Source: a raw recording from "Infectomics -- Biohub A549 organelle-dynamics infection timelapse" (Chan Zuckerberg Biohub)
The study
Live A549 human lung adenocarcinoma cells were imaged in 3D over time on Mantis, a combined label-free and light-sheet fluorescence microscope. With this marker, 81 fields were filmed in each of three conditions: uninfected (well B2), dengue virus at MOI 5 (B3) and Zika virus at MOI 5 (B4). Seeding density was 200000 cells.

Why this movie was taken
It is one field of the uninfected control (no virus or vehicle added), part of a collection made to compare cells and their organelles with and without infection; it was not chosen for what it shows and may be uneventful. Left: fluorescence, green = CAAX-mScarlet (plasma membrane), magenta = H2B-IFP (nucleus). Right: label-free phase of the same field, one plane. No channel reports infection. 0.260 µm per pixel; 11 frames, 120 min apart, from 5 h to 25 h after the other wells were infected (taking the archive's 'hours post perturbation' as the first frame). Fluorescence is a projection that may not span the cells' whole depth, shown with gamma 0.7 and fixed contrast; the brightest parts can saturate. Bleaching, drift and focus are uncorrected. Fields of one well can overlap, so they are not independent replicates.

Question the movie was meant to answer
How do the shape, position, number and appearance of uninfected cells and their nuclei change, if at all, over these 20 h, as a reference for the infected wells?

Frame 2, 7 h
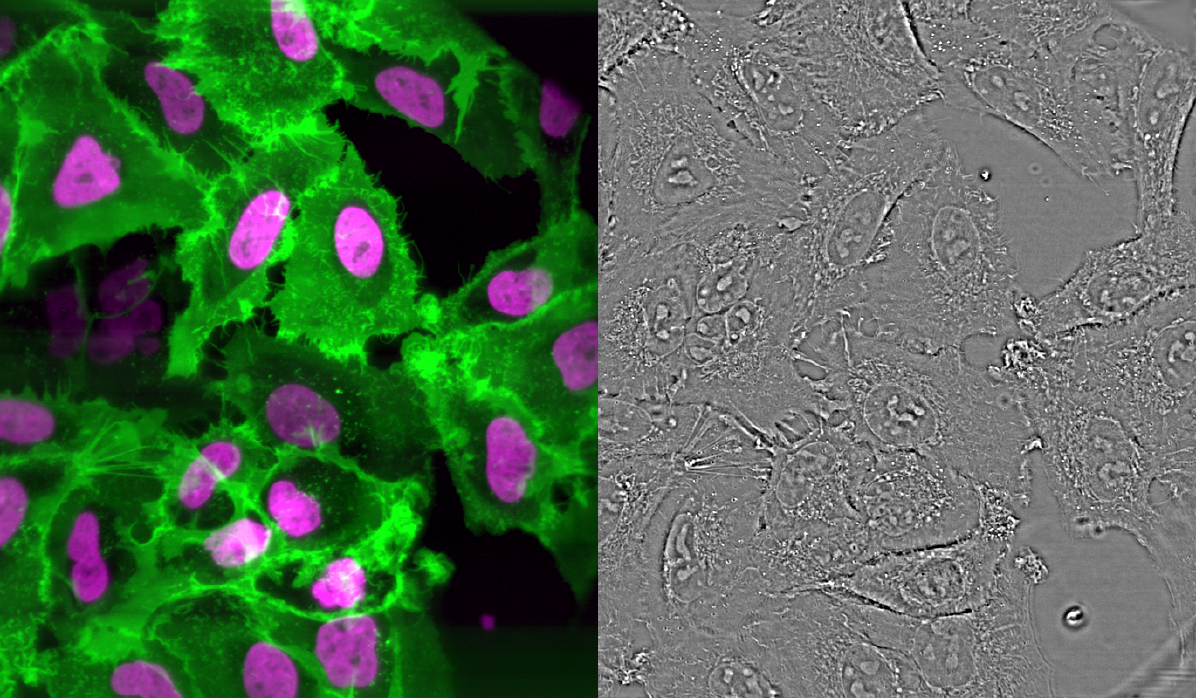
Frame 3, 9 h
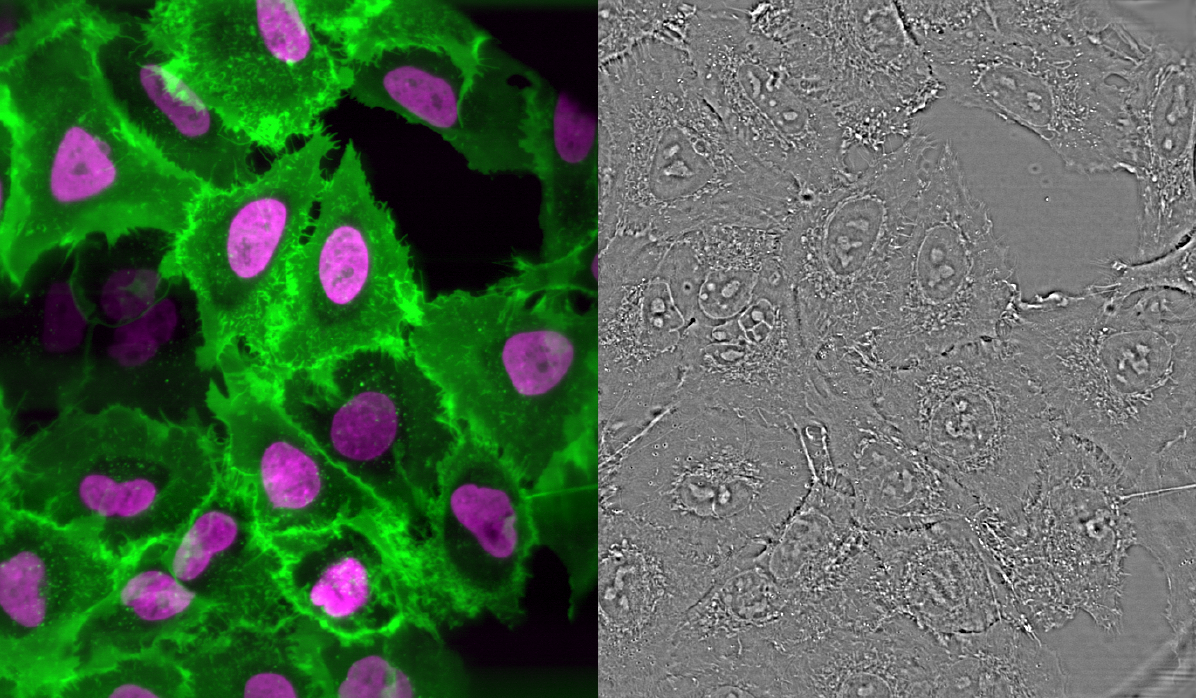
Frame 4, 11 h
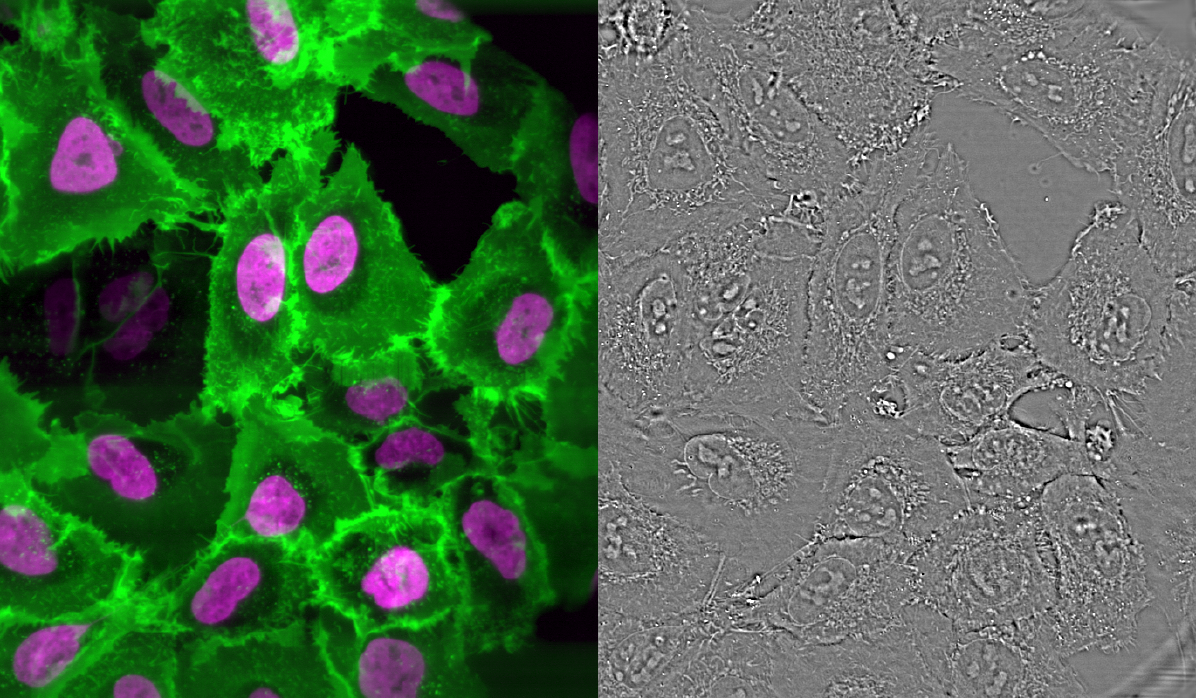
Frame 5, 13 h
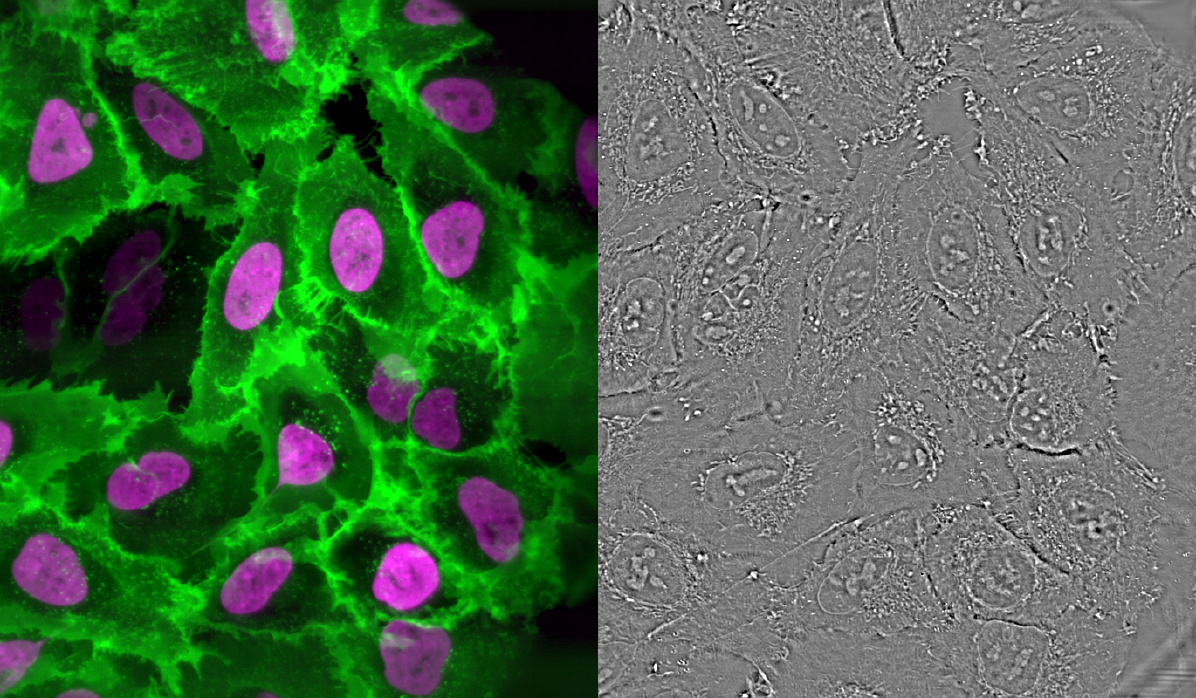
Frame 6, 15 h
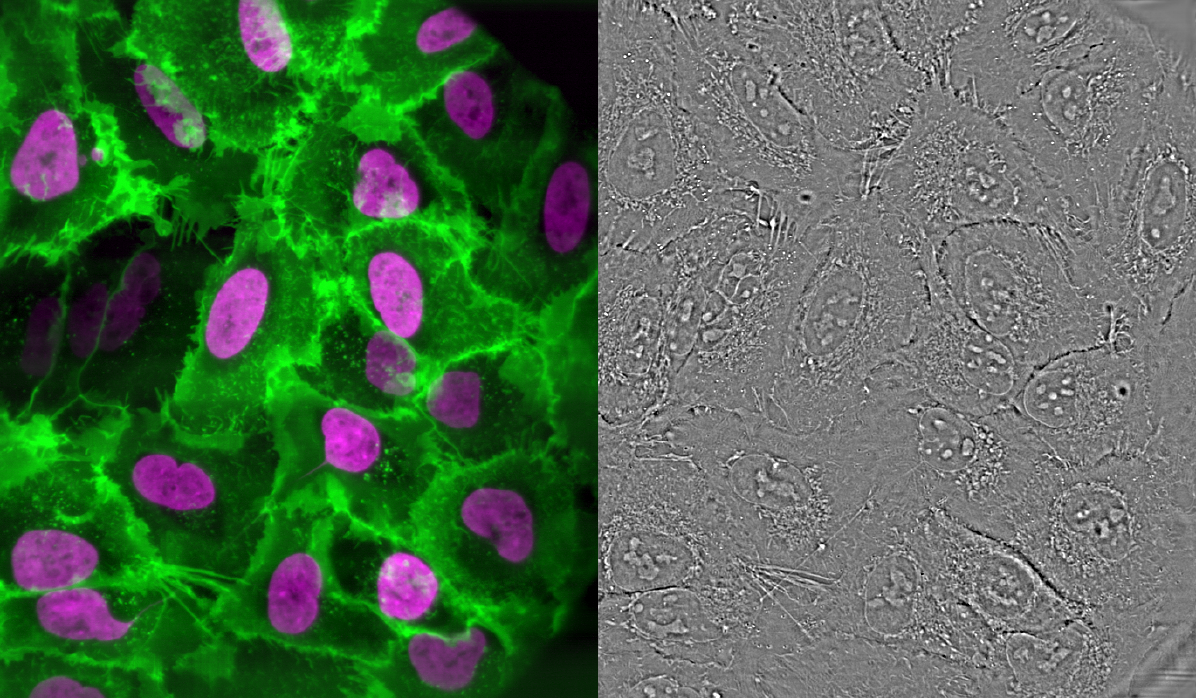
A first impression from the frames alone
An H2B-positive chromatin bridge survives sister migration for 10 h or more, then breaks and leaves a stub on each nucleus. Two nuclei replace one by 7 h. Tapered, frayed facing ends are seen at 7–9 h, a continuous H2B thread at 11 h, a stretched thread at 13–17 h, slack or interrupted arms at 19 h and clearly separated arms at 21 h. Bridges and their breakage are known in human cells. What is valuable here is a whole history in an unperturbed control: formation, stretching to several nuclear lengths through a crowded sheet, breakage and stub persistence. It also sets a background rate question for the infected wells. What broke the bridge is not shown.

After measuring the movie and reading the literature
DNA thread tethers sister cells about twelve hours
In one untreated pair of newly divided human lung cancer cells, a thin thread of chromosome material still linked the two nuclei at least 12 hours later, though they had moved up to about 90 micrometres apart, and it then could no longer be seen, leaving a short tail on each nucleus.

First, what could not be tested. The full-depth H2B stack is not available, so physical breakage, as against thinning or leaving the projection, is inferred. No force, nuclease, DNA-damage, envelope or midbody marker exists, so cause is untested. This is one sister pair in one movie.

When a cell divides, its chromosomes should separate cleanly. Sometimes DNA stays joined and is drawn out between the daughters as a chromatin bridge. Here one nucleus at 5 h becomes two compact nuclei with touching tips at 7 h. At 11 h they are 70 µm apart and joined by an H2B thread with no gap. At 9 h the join is not visible. The middle of the thread is detected in all five frames from 11 to 19 h: at most 1 of 100 same-shaped background traces is as strong. It is not membrane crosstalk. Nuclear centres reach about 90 µm apart at 13 h.

From 21 h the middle is not detected in three of three frames (56, 98 and 20 of 100 null traces as strong; 9 of 100 on an alternative route at 21 h), and each nucleus carries a tail. The first reader's interruption at 19 h is not supported. The bridge lasted at least 12 h; if it parted between 19 and 21 h, it lived 12-16 h.

Evidence against breakage is real. Threads as faint as those at 13-15 h, injected at 21 or 23 h, were missed. Tip-to-tip distance stays at 31-37 µm from 17 to 25 h, the right tail does not clearly shorten, and at 21 h the left arm still points at the other tip. For breakage, the left tail shortens from about 23 to 9 µm and turns away by 25 h. I put parting at 75%.

A membrane tube follows the thread at 17 h (1 of 100 null traces as strong), more weakly at 11-13 h, not significantly at 15 or 19 h, and not at 21 h. An unabscised canal is plausible, not shown.

No thread appeared in five other movies, with at least eight divisions by eye in three of them. No rate or infection comparison follows.

The record has no paper. Umbreit et al. (PMC7347108) already describe induced bridges lasting about 10 h, stretched by migrating cells, breaking in interphase and leaving stubs. Canals around bridges (PMC12528419) and spontaneous U2OS bridges (PMC8505897) are also in print. What remains is one spontaneous A549 example, a reminder that such threads and nuclear tails occur without virus.

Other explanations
1. Bridge persists after 19 h but is too thin, histone-poor or outside the projection: about 25%. Histone loss from stretched bridges is published (PMC7347108) and a 13-15 h-strength thread would be missed.
2. Membrane crosstalk in the H2B channel: about 1%. Bleed about 0.01 and removed; H2B and CAAX uncorrelated along the path, r -0.28 to -0.01.
3. Strip of another nucleus, or chance line: about 1%. 0-1 of 100 same-shape null traces match in each of five frames, and it tapers into both nuclei.
4. Two tails that overlap only in projection and never joined: about 3%. Gap-free at 11 h in the projection; depth untested.
5. Cause of parting: migration or actomyosin force (favoured only by literature), nuclease, late abscission, or the round neighbour that occupies the gap from 19 h. Not separable at 2 h intervals.
6. Origin through H2B-IFP expression or light exposure: possible, untested.

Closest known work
Nearest, opened in passages: PMC7347108 (Umbreit 2020). Bridges last a median of about 10 h from completion of mitosis, reach hundreds of µm as interphase cells migrate, show bends and taut/slack segments before breaking, break by actomyosin force and leave stubs; histone reporters fade on stretched bridges. Same sequence and timing. Differs: induced bridges, mainly RPE-1, GFP-BAF reporter; here spontaneous, A549, H2B, one pair. It also says bridges in less motile lines rarely exceed 100 µm or break before the next mitosis.
PMC8505897 (passages opened): bridges may break in mitosis or persist into interphase; spontaneous bridges in U2OS filmed for 24 min from anaphase.
PMC12528419 (passages opened): canals around chromatin bridges are maintained and DNA can break in an intact canal; HeLa and BE cells, up to 120 min.
PMC2851613 (passages opened): HeLa H2B-GFP under hydroxyurea; bridges give micronuclei and buds.
PMC8699595 and PMC4718638: abstracts only. PMC4644230 (memory lead, believed Maciejowski 2015): not in the open collection.
Left as new: only a spontaneous A549 example with a membrane marker.

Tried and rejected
The first least-cost trace cut corners at 13-15 h and missed the right stub at 25 h. Hand-placed paths refined by dynamic programming replaced it, but their null used random straight lines; this unfair comparison was redone with same-shape paths and injected threads. Dropped from my earlier draft: 'both tails shorten' (only the left clearly does), 'tails end away from the line joining them' (false at 21 h), and parting dated from 17 h. Integrated H2B on the thread was not used (nuclear halo). The ridge detector gave mostly image-edge hits elsewhere. Projection: overlap in depth could make two tails look joined, and a thread outside the projected depth could look broken; untestable without the stack. There is no frame averaging. Saturation is under 0.05% of pixels from 11 h to 23 h and 0.11% at 25 h, so it cannot make the faint thread.

